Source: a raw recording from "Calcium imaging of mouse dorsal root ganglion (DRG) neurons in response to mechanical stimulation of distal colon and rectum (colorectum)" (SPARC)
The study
The authors keep mouse colorectum, spinal nerves and T12 to S1 DRGs connected ex vivo in 32–34°C Krebs solution. They stimulate the colorectum mechanically (distension, mucosal shear), then chemically (acidic hypertonic solution, inflammatory soup), to characterise colorectal afferents and map their cell bodies across ganglia.

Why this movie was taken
It is one of many recordings, across ganglia, mice and stimuli, made to catalogue which neurons respond. It shows the L1 DRG of mouse 20200917 (saline group) during graded colorectal distension (15 to 60 mmHg, read from the file name; "Lyr1" is probably a focal layer). VGLUT2 sensory neurons express GCaMP6f, brighter when calcium rises; widefield. Only a small share of a ganglion's neurons serve the colon. Left: fluorescence as deposited, reduced in size. Right: same field, aligned, each spot's rise over baseline relative to its surroundings (black none, white 6%), lightly smoothed; it hides whole-field changes, and movement, focus shifts, debris or dust can light it up. 175 frames, one in 7 of 1225, so brief events may be missed. No time stamps (complete recordings in the series last about 30–35 s); stimulus onsets and scale are not recorded. The recording was not chosen for its content and may be uneventful.

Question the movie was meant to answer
Do any neurons in this ganglion change their calcium signal during colorectal distension, and if so which, where and when?

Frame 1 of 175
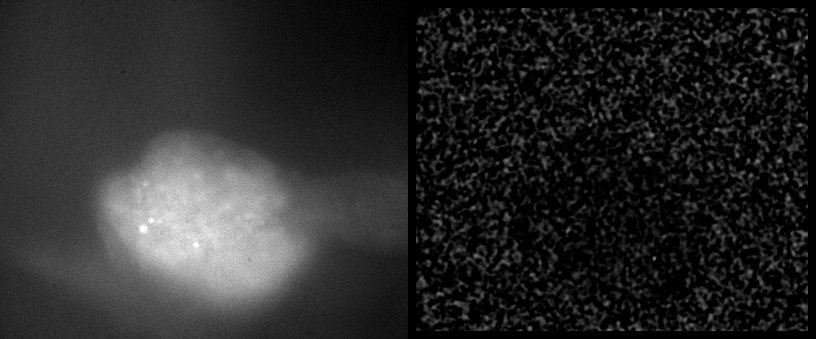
The L1 ganglion is at rest as far as this frame can tell: no cell body stands out in the rise map, whose speckle is noise. A lone pinpoint over the ganglion coincides with a small dark fleck in the raw image, so it is probably debris rather than a neuron.

The ganglion is a packed mass of sensory cell bodies, with a faint nerve trunk leaving one side. Each neuron sends one axon branch to the periphery and one to the spinal cord. Colonic afferents in the lumbar splanchnic pathway are known to have cell bodies at thoracolumbar levels, including L1. Distension should stretch their endings in the gut wall, open mechanosensitive channels and trigger spikes; when these invade the soma, voltage-gated calcium channels open and GCaMP6f brightens. Graded pressure could separate low-threshold from high-threshold afferents.

The diffuse glow reports resting GCaMP6f plus out-of-focus cells and some autofluorescence. A few small somata-like spots, clustered toward the end opposite the trunk, are already bright. They may express more sensor, hold high resting calcium or be damaged; brightness alone does not mean firing. Most L1 neurons serve skin, muscle or other viscera, so few, if any, should respond.

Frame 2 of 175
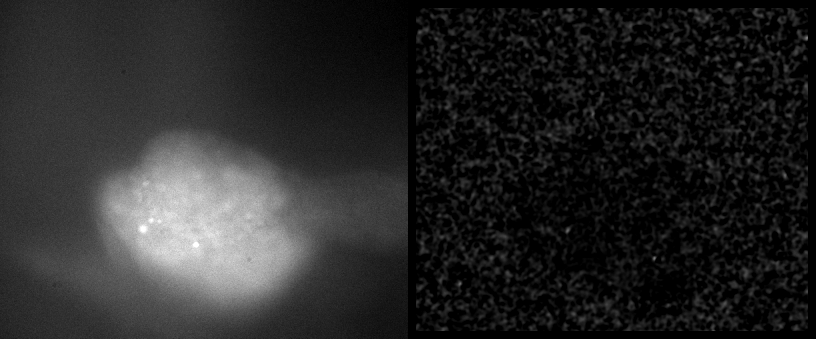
The L1 neurons stay at rest over this interval: no cell-body-sized spot brightens beyond the speckle, and the ganglion's resting glow and its few bright somata look the same. If this recording lasts about as long as others in the series, these frames are roughly 0.2 s apart. A sustained spike train into a soma should usually leave GCaMP6f bright for at least that long, so strong firing in a neuron in focus is unlikely here. A single spike, or firing in a deeper cell, could go unseen.

A faint pinpoint appears beside the cluster of bright somata, but it is much smaller than a soma and no stronger than a noise peak or a slight shift of a bright edge would give, so I do not count it as a response. The pinpoint at the dark fleck persists, which supports debris. The colon has probably not yet been distended, though the onset is unrecorded.

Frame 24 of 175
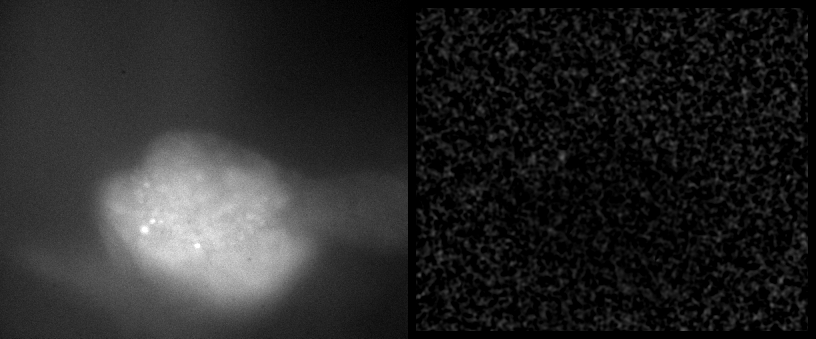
One small L1 neuron at the ganglion margin, far from both the trunk-side lower lobe and the bright cluster, is probably starting to fire. Its patch emerges around frames 22 to 24, reaches nearly 2% above its surroundings, and already stands clear of the speckle. Voltage-gated calcium entry driven by spikes invading the soma would produce this; the next frames must show whether it builds. The other L1 neurons stay quiet and the already bright cells keep their brightness.

The ganglion itself slides at about frame 8 by a small fraction of a soma's width, then holds its new position. A second recording of this ganglion shows the same slide at the same frame, so it is not random drift. The first pressure step probably pulled on the ganglion through the attached nerves. If so, the marginal neuron begins about 2.5 to 3 s after that onset if the recording has the usual length, which is late for a stretch-onset response. The slide itself did not light this patch, so movement is an unlikely cause.

The pinpoint beside the bright somata has gone and the one at the dark fleck has nearly faded, supporting their dismissal as responses.

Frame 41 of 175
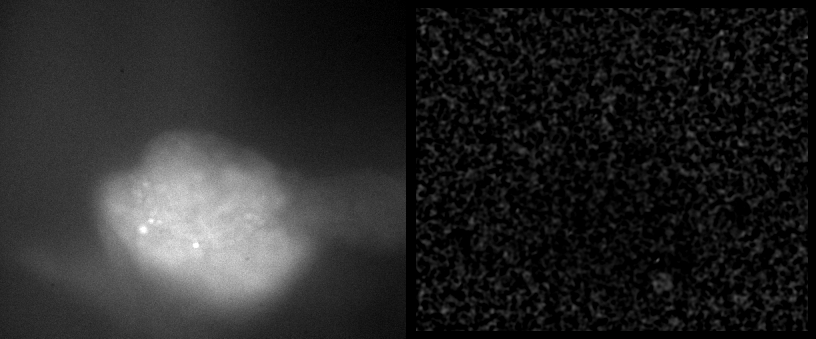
Two L1 neurons have probably fired. The small marginal neuron brightens to about 3% at frames 25 to 28, sags near frame 30, surges again to about 2.5% at frames 32 to 34, and is lost by frames 39 to 40. In the lower lobe, on the trunk side, a larger soma emerges from about frame 25, is clear by frame 28, peaks near 2% between frames 30 and 37, and is weaker but still present now. The small sizes may reflect dilution by out-of-focus glow.

In similar DRG recordings GCaMP6f returns to baseline 1–2 s after a spike (PMC6513768). The marginal cell's two surges suggest at least two spikes or bursts over about 3 s, and the lower-lobe cell's 2–3 s plateau suggests repeated spikes.

The ganglion eases back at frames 31 to 32 and slides again at frame 40, matching a second recording, so the first pressure step probably ended and another began. Neither calcium rise follows those movements: the lower-lobe neuron is brightest across the apparent release. Stretch afferents with afterdischarge, a gut contraction or spontaneous firing could each explain this. No other neuron shows a sustained rise.

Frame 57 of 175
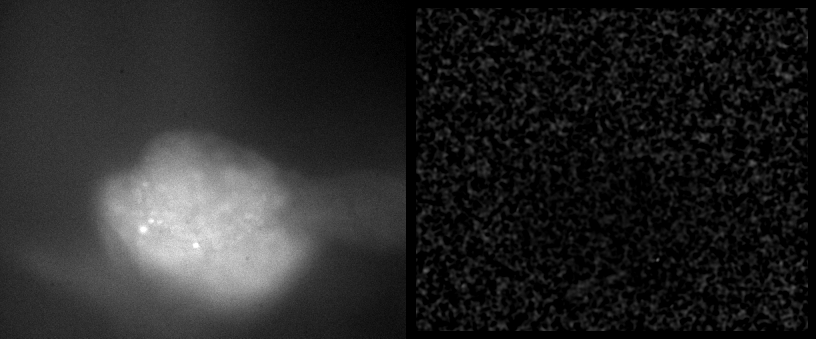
The lower-lobe L1 neuron returns to rest. Its soma signal dips to about 0.9% near frame 42, rebounds to about 1.5% at frame 44, and is close to baseline by frames 47 to 48. The whole transient lasted about 4 s, if the recording has the usual length. The rebound suggests a late spike or short burst rather than one smooth decay. The final fall takes under a second, so ordinary GCaMP6f recovery, as membrane pumps, the endoplasmic reticulum and mitochondria clear calcium, is enough to explain it.

The ganglion stays in the position it took at frame 40, which probably means a second pressure step is being held. Both neurons that fired earlier are silent by frame 48 while that step apparently continues. That is not how an afferent encoding steady pressure should behave, though rapid adaptation or spontaneous bursts could account for it.

The pinpoint at the dark fleck outlasts the soma's transient, which supports treating them as separate. A very faint patch near the ganglion's lower margin at frame 57 is too weak to call. No other neuron shows a sustained rise.

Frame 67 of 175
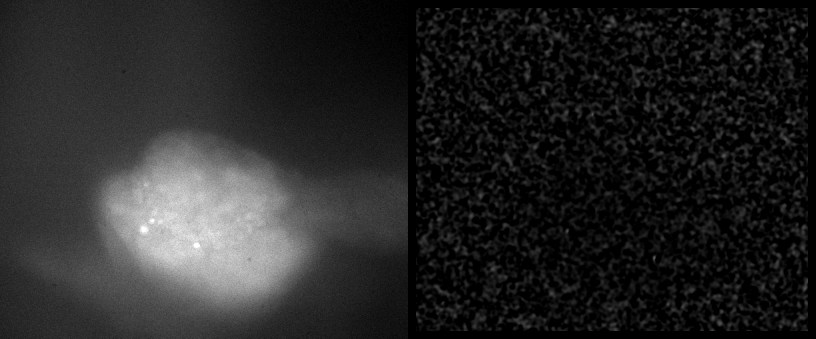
The L1 neurons stay quiet through this stretch, about 2 s if the recording has the usual length. Neither the lower-lobe neuron nor the small marginal neuron that fired earlier brightens again, so their soma calcium remains near baseline.

The ganglion eases back at frames 64 to 66, after holding its displaced position since frame 40. A second recording of this ganglion makes the same move at the same frames, so this probably marks the release of the second pressure step. If so, a step of roughly 4–5 s ended without recruiting either neuron anew. Low-threshold stretch afferents in lumbosacral ganglia respond at every step of a graded distension (PMC6513768), so these two do not behave like that class here. They could have desensitised, or their earlier firing may not have been driven by the gut.

The very faint patch near the lower margin at frame 57 is gone by frame 59, so it was most likely noise. A new pinpoint beside the bright somata, far smaller than a soma, appears with the shift and is better explained by movement. The already bright somata hold their brightness.

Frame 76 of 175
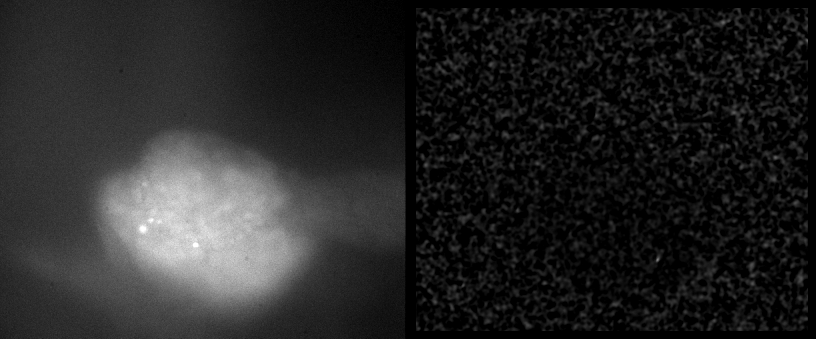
The L1 neurons remain quiet for about another 2 s, if the recording has the usual length. No soma-sized rise builds or holds. The lower-lobe neuron has now been near baseline for about 5–6 s, somewhat longer than its transient, so it is not firing tonically at a rate that would keep calcium visibly raised in its soma. The small marginal neuron is silent too.

The whole ganglion slides at frame 73, in the same direction as before and slightly further. The repeat of this movement at a regular interval, at matching frames in a second recording, points to a third pressure step pulling on the tissue through the nerves. No afferent is visibly recruited in the first half-second after it. An afferent signalling stretch onset should have begun to brighten by now, which weakens that reading of the earlier transients.

By frames 75 to 76 the pinpoint at the dark fleck sharpens into a thin streak. It is far smaller than a soma and brightens with the slide, so it is movement rather than calcium entry.

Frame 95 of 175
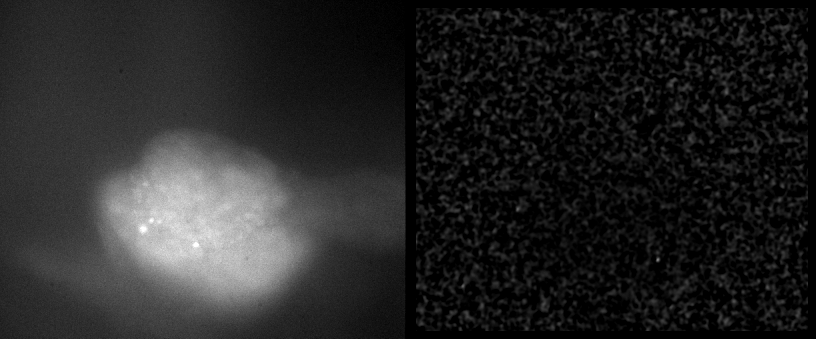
The L1 neurons stay quiet for another 3–4 s, if the recording has the usual length: no soma-sized rise builds or holds, and the already bright somata keep their brightness. The lower-lobe neuron has now been silent for roughly 8–9 s since its transient, and the small marginal neuron longer. GCaMP6f should have recovered well before this, so the sensor could report a new burst; its absence suggests these cells received no further strong drive, or fire too sparsely to show.

The ganglion holds the position it took at frame 73 throughout, so the third pressure step is probably being held. If pressure is climbing through the graded series, high-threshold afferents in focus might be expected to join by now. None visibly does, which weakens the case that the earlier transients were distension responses.

The pinpoint at the dark fleck fades and returns without ever reaching soma size. A tiny spot near the ganglion margin at frame 95 is too small and brief to call.

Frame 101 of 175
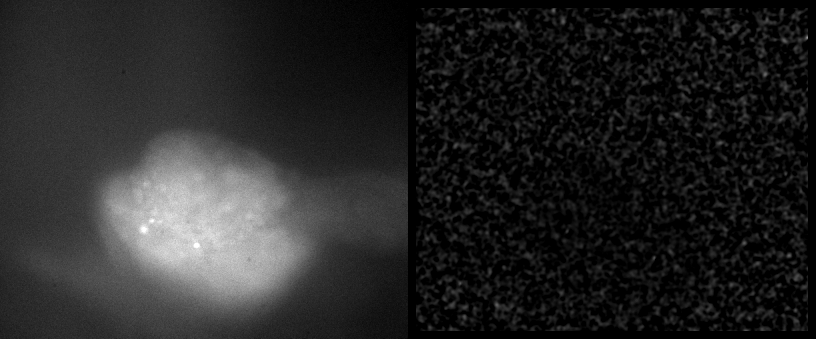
The L1 neurons do not visibly change over this interval, about 1 s if the recording has the usual length. No soma-sized rise builds, the two neurons that fired earlier stay at baseline, and the already bright somata hold their brightness.

The ganglion eases back at frames 97 to 98, as it did at frames 31 to 32 and 64 to 66. A second recording matches these moves frame for frame, so this is probably the release of the third pressure step rather than drift. The lower-lobe neuron was brightest across the first apparent release, but it does not brighten at this one, so firing at pressure release is not a consistent property of the cell. Sparse spikes, or firing deeper in the ganglion, could still go unseen.

The tiny spot near the ganglion margin at frame 95 is soon gone, and the pinpoint at the dark fleck is almost lost by frame 101 as the tissue moves back. That link to movement argues against calcium entry in either.

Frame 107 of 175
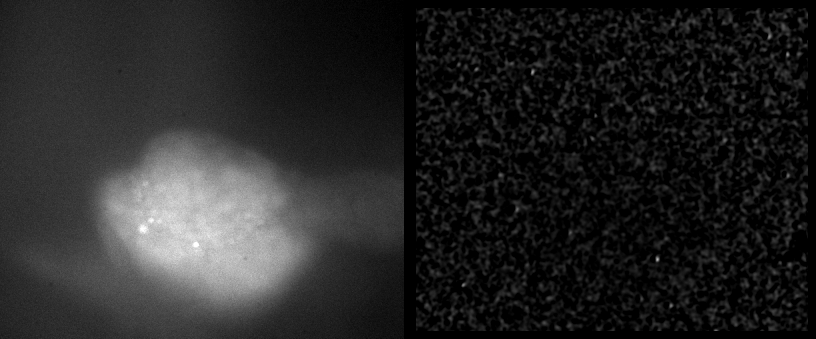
The L1 neurons stay quiet for about another second, if the recording has the usual length: no soma-sized rise builds, the already bright somata hold steady, and the lower-lobe neuron has now been silent for roughly 10–12 s since its transient.

What changes is the tissue's position. Around frame 106 the ganglion slides abruptly relative to the small dark flecks, including the one over it and others beyond its edge, further than at any earlier step. Pinpoints then brighten where flecks have just uncovered the field, both over the ganglion and outside it, where there are no neurons. The flecks are therefore most likely dust in the optical path rather than debris on the ganglion, and the recurring pinpoint is not calcium entry.

This is the fourth such slide at a regular interval, each reaching further, and a second recording repeats them at the same frames. A gut inflated in four rising pressure steps, tugging on the attached nerves, explains that pattern far better than drift. The movement probably marks the onset of the highest pressure, but no afferent visibly fires in its first moments.

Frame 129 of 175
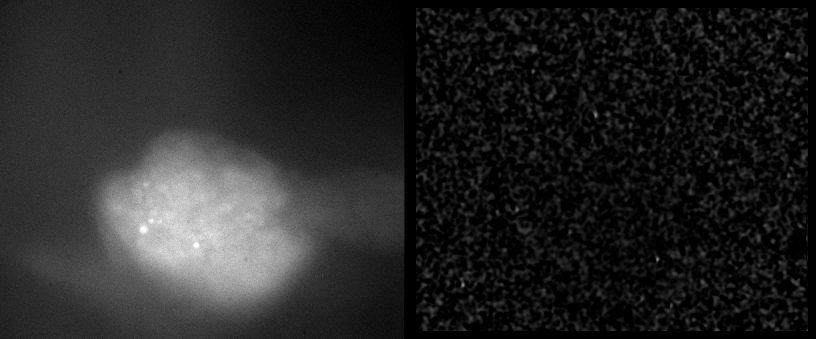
A second lower-lobe L1 neuron may be starting to gain calcium. About two soma widths from the one that fired earlier, on the ganglion-centre side of the lobe, a soma-scale signal creeps up from about frame 115 and averages roughly 0.7% through frame 129. It is too faint to pick out of the speckle by eye, so it needs support from what follows. The neuron that fired earlier and the small marginal neuron both stay near baseline, and the already bright somata keep their brightness.

The pinpoints left by the slide at frame 106 persist together, over the ganglion and outside it alike, through frame 125, and several weaken by 129. The ganglion therefore holds its most displaced position for about 4–5 s, if the recording has the usual length, which fits a held fourth and highest pressure step.

A slow climb late in that step could be a high-threshold afferent firing sparsely, with spikes summing in the soma. The tissue's displacement could also contribute, so the rise is only a candidate while the ganglion remains shifted.

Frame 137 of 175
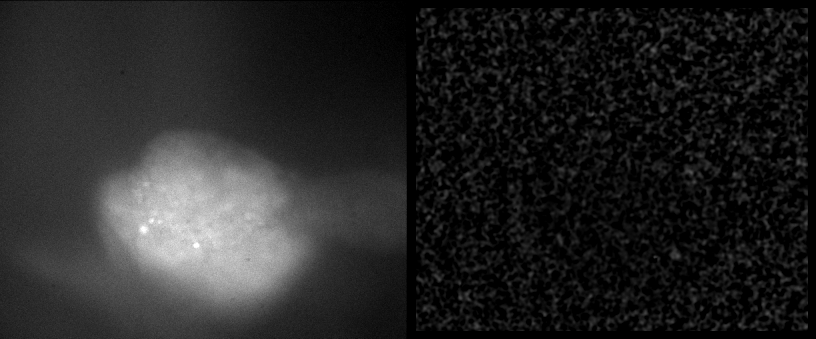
A second neuron in the trunk-side lower lobe has probably fired. Its soma-sized patch lies about two soma widths from the neuron that fired at frames 25 to 47, so it is a different cell; that earlier neuron stays at baseline. The patch is near the noise at frame 133 and clearest at frames 135 to 137, when the soma is about 1.3% above its surroundings. Because its signal had been creeping up since about frame 115, sparse spikes have probably been adding calcium for some 4 s, if the recording has the usual length.

The ganglion eases back at frame 130 and the slide-related pinpoints are then nearly gone, yet the patch goes on brightening. Movement is therefore an unlikely cause. A second recording of this ganglion shows an active soma at the same place, which supports a real neuron.

The return probably marks release of the highest pressure. A rise that starts during that step and outlasts it would fit a high-threshold afferent with afterdischarge, but also spontaneous firing or a gut contraction. No other neuron visibly joins it.

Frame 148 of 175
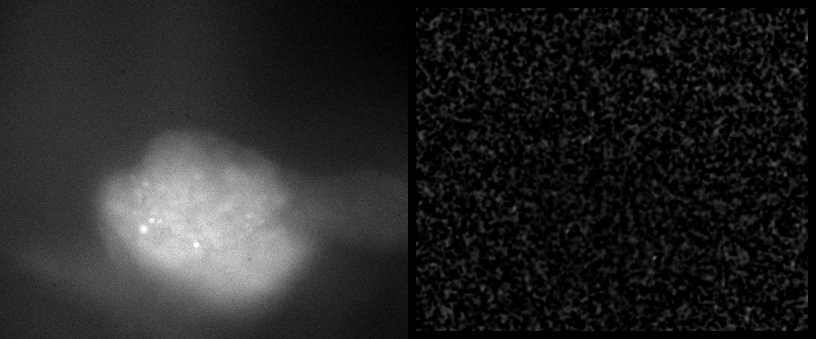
The second lower-lobe L1 neuron returns to rest. Its soma-sized patch weakens at frame 138, is lost in the speckle by frames 139 to 140 and does not return through frame 148, about 2 s if the recording has the usual length. The fall takes well under a second, as expected if spiking stopped and the small calcium load was cleared. The event is weak, so it remains less certain than the first lower-lobe transient.

The ganglion drifts slowly back toward where it began, without another abrupt slide, so no further pressure step seems to start. The neuron fell silent about 1.5–2 s after the apparent release, which would fit an afferent losing its drive as the gut wall relaxed; with one event, chance timing fits equally well.

The pinpoint at the dark fleck re-emerges around frames 144 to 148 as the tissue shifts slightly against it, again far smaller than a soma. The first lower-lobe neuron, the small marginal neuron and the already bright somata show no change, and no other neuron is recruited.

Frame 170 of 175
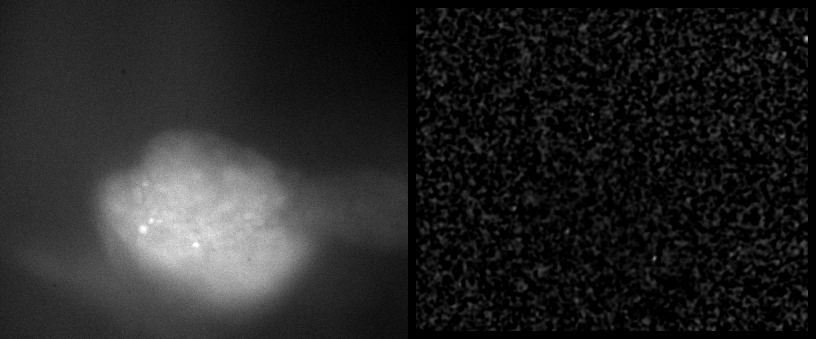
The L1 neurons stay essentially quiet for about another 4 s, if the recording has the usual length. The first lower-lobe neuron remains at baseline, now roughly 21–24 s after its transient, and the small marginal neuron stays silent. The second lower-lobe neuron shows at most a sub-1% flicker near frames 166 to 169, and a faint patch at the margin near frames 159 to 163 is no clearer; both are too close to noise to call. The already bright somata keep their brightness.

The ganglion has drifted back to about its starting position and no new abrupt slide occurs, so the gut is probably no longer being stepped to higher pressure. The pinpoint at the dark fleck strengthens by frames 166 to 170, when fainter points also appear at the edge of the field, where there are no neurons; the tissue's position against dust explains these.

Three neurons have shown candidate transients, none repeated across the four apparent pressure steps. A non-desensitised low-threshold stretch afferent should respond at each, so spontaneous firing remains as plausible as distension. Colonic afferents may also lie out of focus or project from other ganglia.

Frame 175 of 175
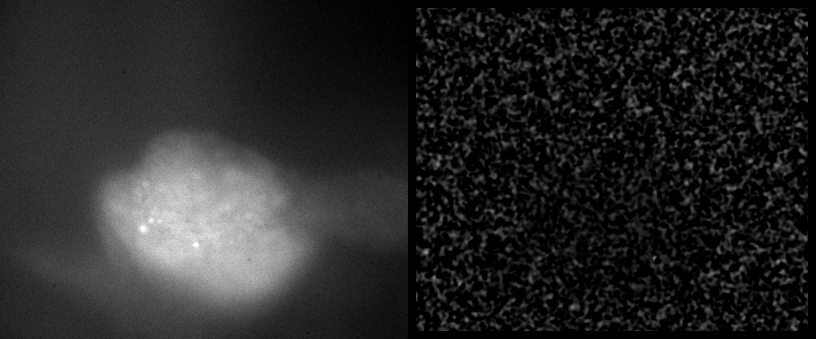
The L1 neurons end the recording at rest: over this last second or so, if it has the usual length, no soma-sized rise builds, the three neurons that fired earlier stay near baseline and the already bright somata hold steady. The speckle strengthens at frame 175 across the whole field, including where there are no neurons, so it is noise (less smoothing at the end of the record, as at frame 1) rather than calcium entry.

For the question asked, three neurons probably raised their calcium once each: a small marginal one at frames 22 to 39, one in the trunk-side lower lobe at frames 25 to 47, and, less certainly, a second lower-lobe neuron at frames 115 to 138. The ganglion's own movements suggest four pressure steps, near frames 8–31, 40–64, 73–97 and 106–129. The first two neurons fired late in the first step and into the gap after it, and not at the higher ones. The third rose during the highest step and outlasted it. High-threshold or adapting colonic afferents are possible, but so are spontaneously active cells or ones serving another organ. The pressure trace would separate these. Silence elsewhere does not exclude sparse spiking or responders out of focus.

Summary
Sensory neurons in the L1 ganglion carry signals from peripheral endings to the spinal cord. Colonic afferents among them should fire when the gut wall stretches; spikes invading the soma open calcium channels, and GCaMP6f brightens.

Times assume the usual 30–35 s recording. A small neuron at the ganglion margin rose from about frame 22, peaked near 3% at frames 25–28, surged again at 32–34 and was lost by 39–40 (4–8 s). A larger neuron in the trunk-side lower lobe rose from about frame 25, peaked near 2% at frames 30–37, rebounded at 44 and was near baseline by 47–48 (4–10 s). A second lower-lobe neuron, about two soma widths away, crept up from about frame 115, reached about 1.3% at frames 135–137 and faded by 140 (20–28 s).

The ganglion slid and held its position four times, near frames 8–31, 40–64, 73–97 and 106–129, reaching further each time. These are probably the four pressure steps. Persistently bright somata did not change.

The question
The movie answers partly. Two neurons probably raised their calcium once each early on, and a third, with less certainty, late. No other focused neuron showed a convincing sustained rise.

Whether distension caused these rises is not settled. The pressure record is missing, and the steps are inferred from tissue movement. The first two neurons fired late in the first step and across its release, and not at the higher steps, whereas lumbosacral low-threshold afferents respond at all four steps and high-threshold ones at the upper three (PMC6513768). The third rose during the highest step but outlasted it. Adaptation, desensitisation, afterdischarge, spontaneous firing or input from another organ all remain possible. Pinpoints at dark flecks follow movement and are not responses. Sparse spikes, brief events between sampled frames and out-of-focus responders could have been missed.

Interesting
1. The ganglion's slides probably report the distension itself, pulled through the attached nerves. A second recording of this ganglion repeats them frame for frame, and similarly timed moves occur in other mice's ganglia, so I am confident they are time-locked to the protocol, less so that each equals one pressure step. Synchronised pressure and gut video would test this.

2. The first lower-lobe neuron probably fires at different times in different runs. In the second recording, a soma at the same place was quiet until about frame 106, then rose by about 6% as the fourth slide began. The second lower-lobe site was also active there, at other times. This suggests real but variable activity, perhaps spontaneous firing or changing sensitivity. Repeated distensions with undistended controls would separate these.

3. A few small somata, mostly clustered opposite the trunk, stay bright without visible fluctuation. They could express more sensor, hold high resting calcium, be damaged or be autofluorescent. In the second recording a soma near one of them rose by about 2%, so at least that one may be a live, responsive neuron. I am confident they are stable here, but not why. Excitation near GCaMP's calcium-independent wavelength, a viability dye and a sensor-negative ganglion would help.

